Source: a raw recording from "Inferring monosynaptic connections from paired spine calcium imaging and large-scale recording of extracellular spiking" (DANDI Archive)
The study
Embryonic Wistar rat cortical neurons are grown on high-density microelectrode arrays (26,400 electrodes). Calcium in dendrites and spines is imaged while about 1,000 electrodes record spiking, to ask whether the neuron driving a given spine can be identified by matching its calcium signal to spike trains.

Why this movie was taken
It is one of many such paired recordings (culture 2282), not chosen for what it shows. Activity is spontaneous; no stimulus or drug is recorded. An unnamed fluorescent indicator brightens when calcium rises. Left panel: fluorescence, fixed contrast, gamma 0.6. Right panel: same field, dF/F against each pixel's 25th percentile in the clip, from -1.9% (black) to +11.5% (white); the camera offset was not removed, so true changes are understated. Spinning-disk confocal, one plane, 7.3 frames/s; two raw frames averaged per movie frame (about 0.27 s), pixels binned 2x2 and resized, so brief or spine-sized signals may be blurred. Clip 0 to 43.28 s, raw frames 830-1149 of 1200; no motion or bleaching correction. Scale not recorded; the view may be rotated or mirrored. Electrodes simultaneously recorded 66 sorted units, not necessarily cells in view. A faint regular grid would be the chip's electrodes.

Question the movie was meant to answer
Where and when does calcium change in these neurons and their processes during spontaneous activity, and how does this relate to the recorded spiking?

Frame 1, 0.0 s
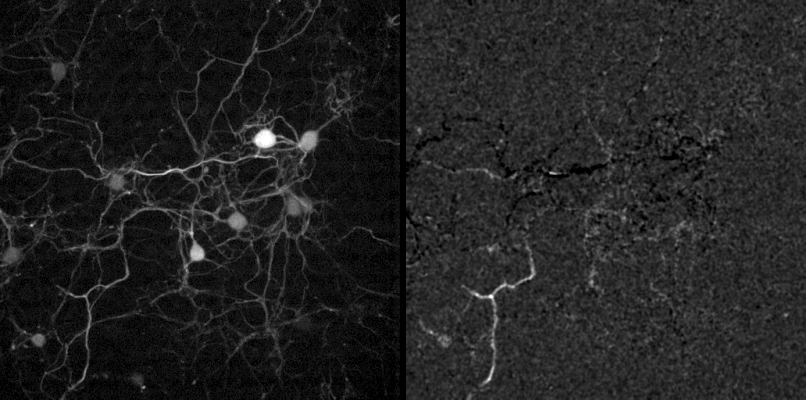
This is a living network of cortical neurons: about ten cell bodies with branching dendrites, among finer processes that probably include axons. In such neurons, spikes open voltage-gated calcium channels in the soma and dendrites, while glutamate lets calcium into spines, mainly through NMDA receptors. Pumps and exchangers then clear it over hundreds of milliseconds to seconds, so the indicator blurs fast spikes into slower transients. The experiment asks which recorded spike trains match the calcium in particular dendrites and spines. Steady brightness is a poor guide to activity: the brightest soma may simply hold more indicator or have high resting calcium, and it shows almost no change here.

The network is mostly quiet, but not uniformly. One branched neurite at lower left has raised calcium along its length and through its branch point, suggesting that a regenerative event or back-propagating spikes recently invaded the whole arbor rather than one synapse acting alone. We join this event partway, so its onset is unseen. A small soma nearby and some fine central processes are weakly elevated. The thick dendrite crossing the field lies mostly below its clip baseline, which could mean lower calcium than later; the bright sliver beside its dark edge suggests slight movement or focus drift instead.

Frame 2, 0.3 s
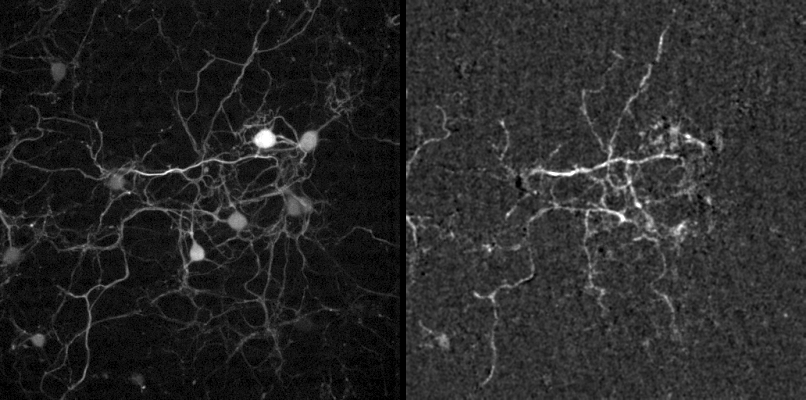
Several neurons are active together now: calcium rises within one frame interval along the thick crossing dendrite (from about baseline to 11% above it), in the central arbor with its two upward branches, and more weakly in the far-left neurites and the right-hand dendrite. Spikes back-propagating through each cell and opening calcium channels along whole branches would do this. They could share a burst of synaptic input or simply fire in the same 0.27 s; no large network peak is logged by the electrodes at this moment, and we cannot tell which cell led. Dendrites change more than most somata, as expected from their higher surface-to-volume ratio. The crossing dendrite keeps the same apparent width as it brightens, which a dendrite coming into focus would not do.

The lower-left neurite is meanwhile dimming, as calcium is cleared. It appears to meet a bend of a longer dendrite that leads to a central soma, but that dendrite is brightening while it fades. It therefore probably belongs to another neuron that merely touches or crosses there, and its main stem runs out of the field at the other end.

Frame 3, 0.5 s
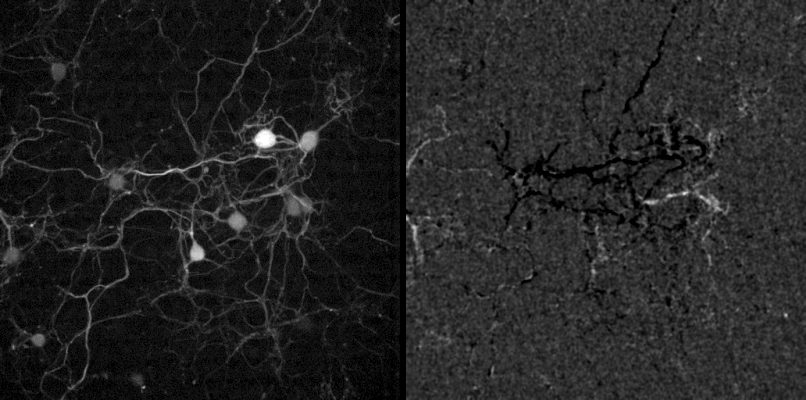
The crossing dendrite and the central arbor have probably cleared the calcium of their last spikes. Both go from about 11% above baseline to below it within one 0.27 s step. That is fast but ordinary: after a single spike, indicator fluorescence in thin cortical dendrites decayed with a time constant of about 0.2 s (PMC2034355), so roughly three-quarters would be gone by the next frame. They end below baseline because frequent firing lifts the percentile baseline above true rest. A shift of focus is unlikely, since the crossing dendrite is as sharp when dim as when bright.

The right-hand dendrite and the far-left neurites do not follow. They stay raised or climb slightly while the centre empties, as expected if different neurons fire at different moments. The somata barely change, because their larger volume dilutes the same calcium entry.

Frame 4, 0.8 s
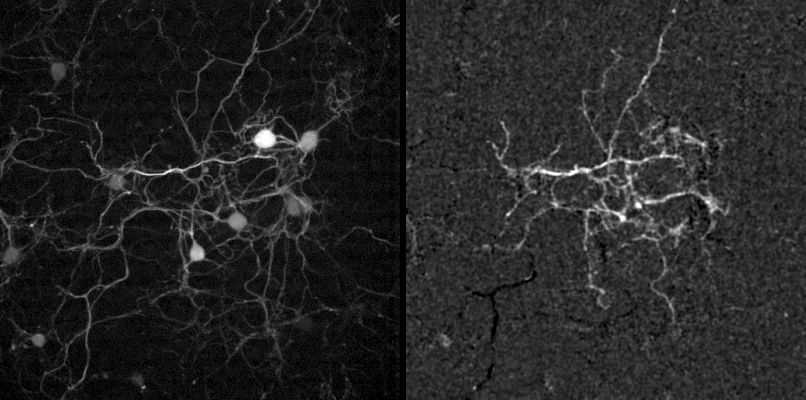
The crossing dendrite and the central arbor have probably fired again, about half a second after their previous flash. Both rise from below baseline to about 11% above it in one step, with no change in the crossing dendrite's apparent width, so calcium entry explains this better than focus. The repeat suggests that these two cells fire tonically or in short runs, though two coinciding flashes cannot show whether one drives the other or a common input drives both.

The lower-left neurite falls to just below its baseline while the central dendrites brighten, the opposite of their pattern at 0.0 s. That is what a separate neuron on its own schedule would do, and it leaves the first note's spike-driven event there intact.

The dendrite leading to the right-hand soma has now climbed for three steps, to about 8% above baseline, while the mesh around it reversed twice. Calcium summing over several spikes, or a longer depolarisation, would build like this. Bright spots at its inner end and beside the central soma could be local calcium or thicker stretches of dendrite; one frame cannot tell.

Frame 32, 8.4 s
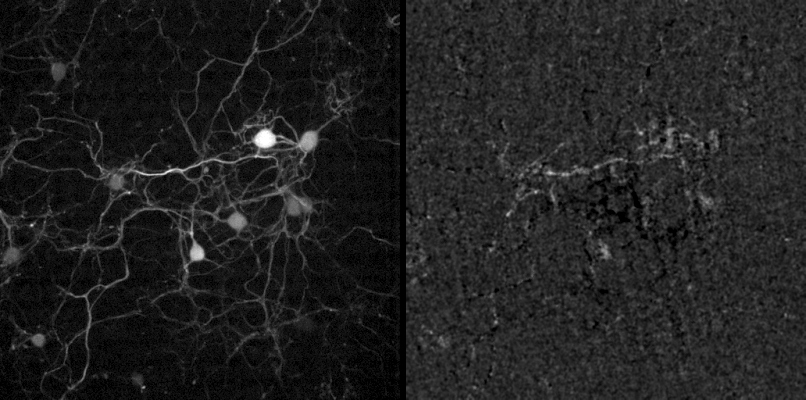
Separate neurons have kept flashing, and the right-hand dendrite gave the clearest calcium transient. From 1.4 s it stood about 12% above baseline for two frames and then declined steadily, to 3% by 2.4 s, while the crossing dendrite and the central arbor reversed beside it. A short burst of spikes whose calcium summed and was then extruded would give this course. The dendrite is near baseline now.

The crossing dendrite and central arbor alternate: in the last three frames one is high when the other is low, so they probably belong to different neurons rather than to one bursting cell. They did light together at about 6 s, close to a modest network peak logged at 6.2 s (104 spikes per 0.25 s against a median of 60), though such coincidences also happen without one. Neither holds a lasting rise, which suggests isolated spikes or very short bursts cleared between flashes. The lower-left neurite is back near baseline.

The teardrop-shaped soma below the centre is faintly raised for several frames while the dendrites reverse. That could be slow calcium left by a few spikes, but at about 2% it is a weak lead that would need a matching spike train.

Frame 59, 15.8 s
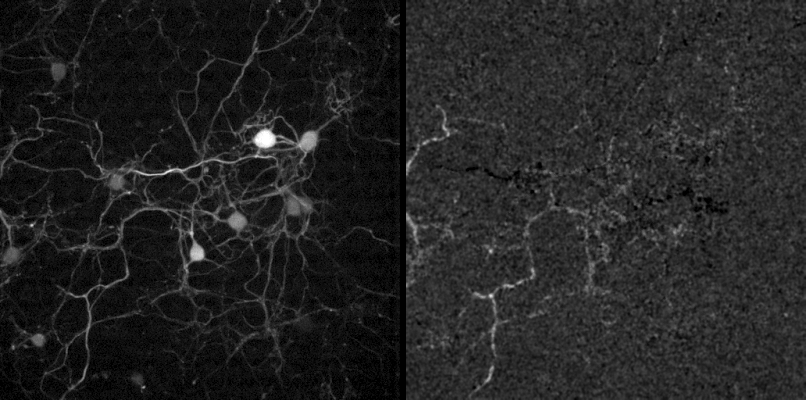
The network has just passed through a shared event and then a long local one. At 12.0 s the crossing dendrite, central arbor, upward branches, right-hand dendrite and far-left neurites all brightened in a single frame, about 0.2 s after the electrodes logged a strong network peak (206 spikes per 0.25 s at 11.8 s). Recurrent excitation that recruits several cells at once fits this, and most arbors were back at or below baseline one frame later, as thin dendrites clear calcium within a few hundred milliseconds.

The lower-left neurite took little part in that flash, but rose afterwards. It has been raised through its branch point since about 12.8 s, mostly by 3–8%, while the crossing dendrite and the central arbor have flashed and emptied several times. Repeated firing of its own neuron, with calcium summing between spikes, is the likeliest cause; sustained synaptic input or a dendritic plateau could also hold it up. Far-left neurites have just brightened too, but on their own timing.

The somata stay near baseline, and the teardrop soma's faint rise has weakened, so it remains a poor lead.

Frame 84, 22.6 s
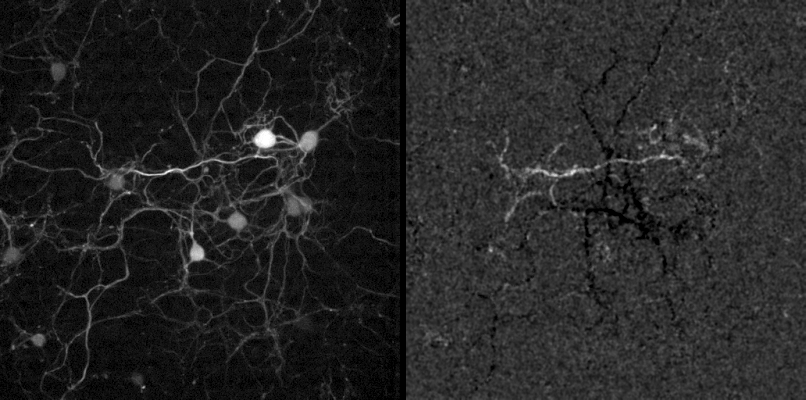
A network burst has just recruited several neurons, the right-hand one most strongly. At 21.8 s, about 0.2 s after the largest network peak logged so far (217 spikes per 0.25 s at 21.6 s), the right-hand dendrite and its fine branches jumped to 21% above baseline, together with the crossing dendrite, the left-hand branches, the lower-left neurite and the far-left neurites. The central arbor flashed one frame later, so it either joined late or fired by its own rhythm. In other cortical cultures such bursts spread by recurrent synaptic excitation; here the timing supports that but does not prove it.

The right-hand dendrite then fell to 9%, 3% and 1% in successive frames, more than halving at each step. That smooth decline is what calcium extrusion after a burst looks like. The lower-left neurite, whose long rise had ended soon after 16.3 s, brightened with the burst and faded over about half a second.

Now the upward branches and the central mesh are low together while the crossing dendrite is high again. These branches belong mainly to the central arbor and pass over or under the crossing dendrite, so I was wrong to call them its branches when they first lit.

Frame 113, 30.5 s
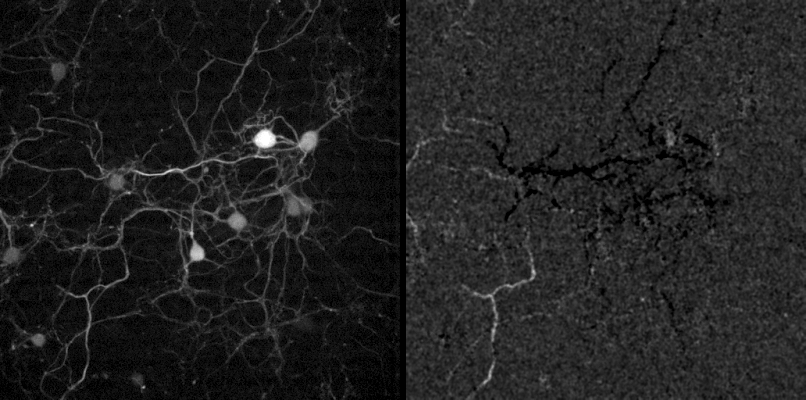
The crossing dendrite, central arbor, upward branches and lower-left neurite fired together at 30.2 s, in the same frame as a modest network peak (109 spikes per 0.25 s at 30.3 s). The first two rose from below baseline to about 12% above it and were below it again one frame later, so this looks like one or a few spikes per cell, cleared at the ordinary speed of thin dendrites. The right-hand dendrite did not join. A still larger shared flash at 25.3 s came without a logged peak, so coinciding flashes among these cells do not always mean that the whole network is firing.

The lower-left neurite, on its own time course, is still raised one frame after the crossing dendrite has emptied, with far-left neurites also bright. Slower clearance, or another spike of its own neuron, could explain this.

The brightest soma flashed by about 3% with the crossing dendrite at 30.2 s and fell back with it. The two seem to move together, so that soma is a candidate source of the dendrite, although the left-hand soma at its other end is another. The teardrop soma stays a weak lead.

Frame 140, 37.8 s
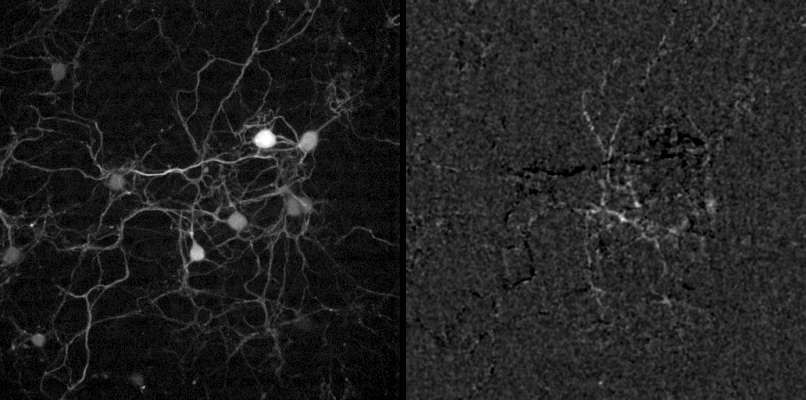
Nearly every arbor in view joined one burst at 37.0–37.3 s, around a network peak logged at 37.1 s (107 spikes per 0.25 s). The lower-left neurite rose first, at 36.7 s, then the crossing dendrite, and by 37.3 s the central arbor, right-hand dendrite and far-left neurites were bright as well. Spread of recurrent excitation from cell to cell fits this order, but an independent spike in the lower-left neuron just beforehand would look the same. Most arbors were at or below baseline within two frames, as thin dendrites clear calcium quickly; the lower-left neurite faded over about half a second.

The right-hand neuron also fired strongly almost alone. At 35.1 s its dendrite reached 19% above baseline and was still at 12% a frame later, while the crossing dendrite was low and no large network peak was logged. The central arbor flashed just before it, so input from that cell is possible but unproven. A cell can thus burst on its own schedule as well as with the network.

The somata again show little: the brightest soma rose by about 2% with the crossing dendrite and fell back, and a small patch at the right-hand soma is weakly raised.

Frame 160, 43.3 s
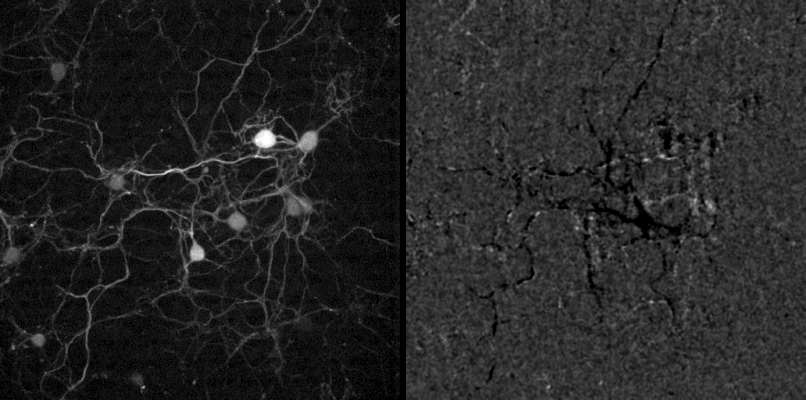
Different neurons raised calcium at different moments here, and the central one has now fallen quiet. Within the last second, the lower-left neurite and, weakly, the crossing dendrite brightened first. The central soma's dendrites, the mesh and the upper branches then lit as one arbor, followed by the right-hand dendrite. The crossing dendrite hardly changed when the central arbor it meets lit up, as expected if spikes back-propagate through one cell at a time. The same central arbor is now about 4% below baseline, along with part of the central soma. Calcium clearance during a pause explains this, because frequent firing raises the percentile baseline and makes rest look dark; fluorescence in thin dendrites falls with a time constant of about 0.2 s after a single spike (PMC2034355).

The cells also fired together in this stretch: at 40.0 s the crossing, central and right-hand dendrites and the lower-left neurite flashed in one frame, and the crossing dendrite then sank to 7% below baseline. Yet at 38.9 s, next to a network peak logged at 38.8 s, the right-hand dendrite lit while the central arbor was low, so a network peak does not recruit every cell.

Bright slivers beside dark edges on the crossing dendrite reflect a slow sideways drift, far too slow to make the flashes. Spike trains matching each arbor would settle which unit is which.

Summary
These cultured cortical neurons fired often, mostly on separate schedules, with occasional shared bursts. In such cells, spikes invade the dendrites and open calcium channels; pumps and exchangers then clear the calcium. Thin dendrites change more than somata because they have more membrane per volume, and here most somata barely moved.

Whole arbors changed as units: the crossing dendrite, the central soma's arbor with its upward branches, the right-hand dendrite and the lower-left neurite each kept a distinct time course. The central arbor flashed about 1.3 times a second, typically 0.8 s apart. The right-hand dendrite gave fewer, larger transients, near 1.4, 21.8, 35.1 and 37.3 s, which more or less halved from frame to frame. The lower-left neurite stayed raised from about 12.8 to 16.3 s. The three most synchronous moments, at 12.0, 21.8 and 37.3 s, each followed a recorded network peak by about 0.2 s.

Focus shifts do not explain the flashes. Dendrites kept the same width whether bright or dim, nearby neurites outside these arbors did not follow, and sideways drift was slow and tiny. One-frame falls are ordinary for thin dendrites, whose indicator signal decays with a time constant of about 0.2 s after a spike (PMC2034355).

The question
The movie answers much of the where and when. Calcium changes mainly along dendritic arbors, repeatedly and cell by cell, with small changes in some somata: the central soma follows its arbor, and both the brightest and the left-hand soma follow the crossing dendrite, so its parent soma is unresolved. It does not show when each event starts, because averaging to 0.27 s hides onsets, blurs closely spaced spikes and could make faster regular firing look slower. Single-spine signals cannot be resolved reliably. The relation to spiking is answered only in outline: shared flashes follow the strongest recorded network peaks (11.8, 21.6 and 37.1 s among eight), but weaker peaks at 19.5 and 38.8 s recruited few of these arbors strongly, and many flashes, such as 25.3 and 35.1 s, had no listed peak. The 66 units are not assigned to these cells.

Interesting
1. The arbors flash by cell, the central one about every 0.8 s without clear locking to network peaks. This could be tonic firing by individual neurons. I am fairly confident of separate schedules, less of the true rate, because sampling could alias faster firing. Matching arbor-wide traces to units should find one spike train per arbor; tetrodotoxin should abolish the flashes.

2. The lower-left neurite meets the central soma's dendrite but shows no correlation with it, so it is probably another neuron's dendrite, with its soma outside the field. A distal branch with its own local spikes is a less likely alternative. My confidence is moderate. Tracing in three dimensions and NMDA-receptor block would separate these.

3. The longer rises in the kymograph, near 1–2.6, 21.6 and 34.8 s, coincide with the right-hand dendrite's large transients, and a fine branch that follows that dendrite meets the sampled line beside the central dendrite. They are therefore probably overlapping signals from two cells rather than long bursts of the central one. Of these, only the 21.8 s event followed a network peak. Unit bursts at those times, or loss of the shared events under glutamate-receptor block, would test recurrent drive.

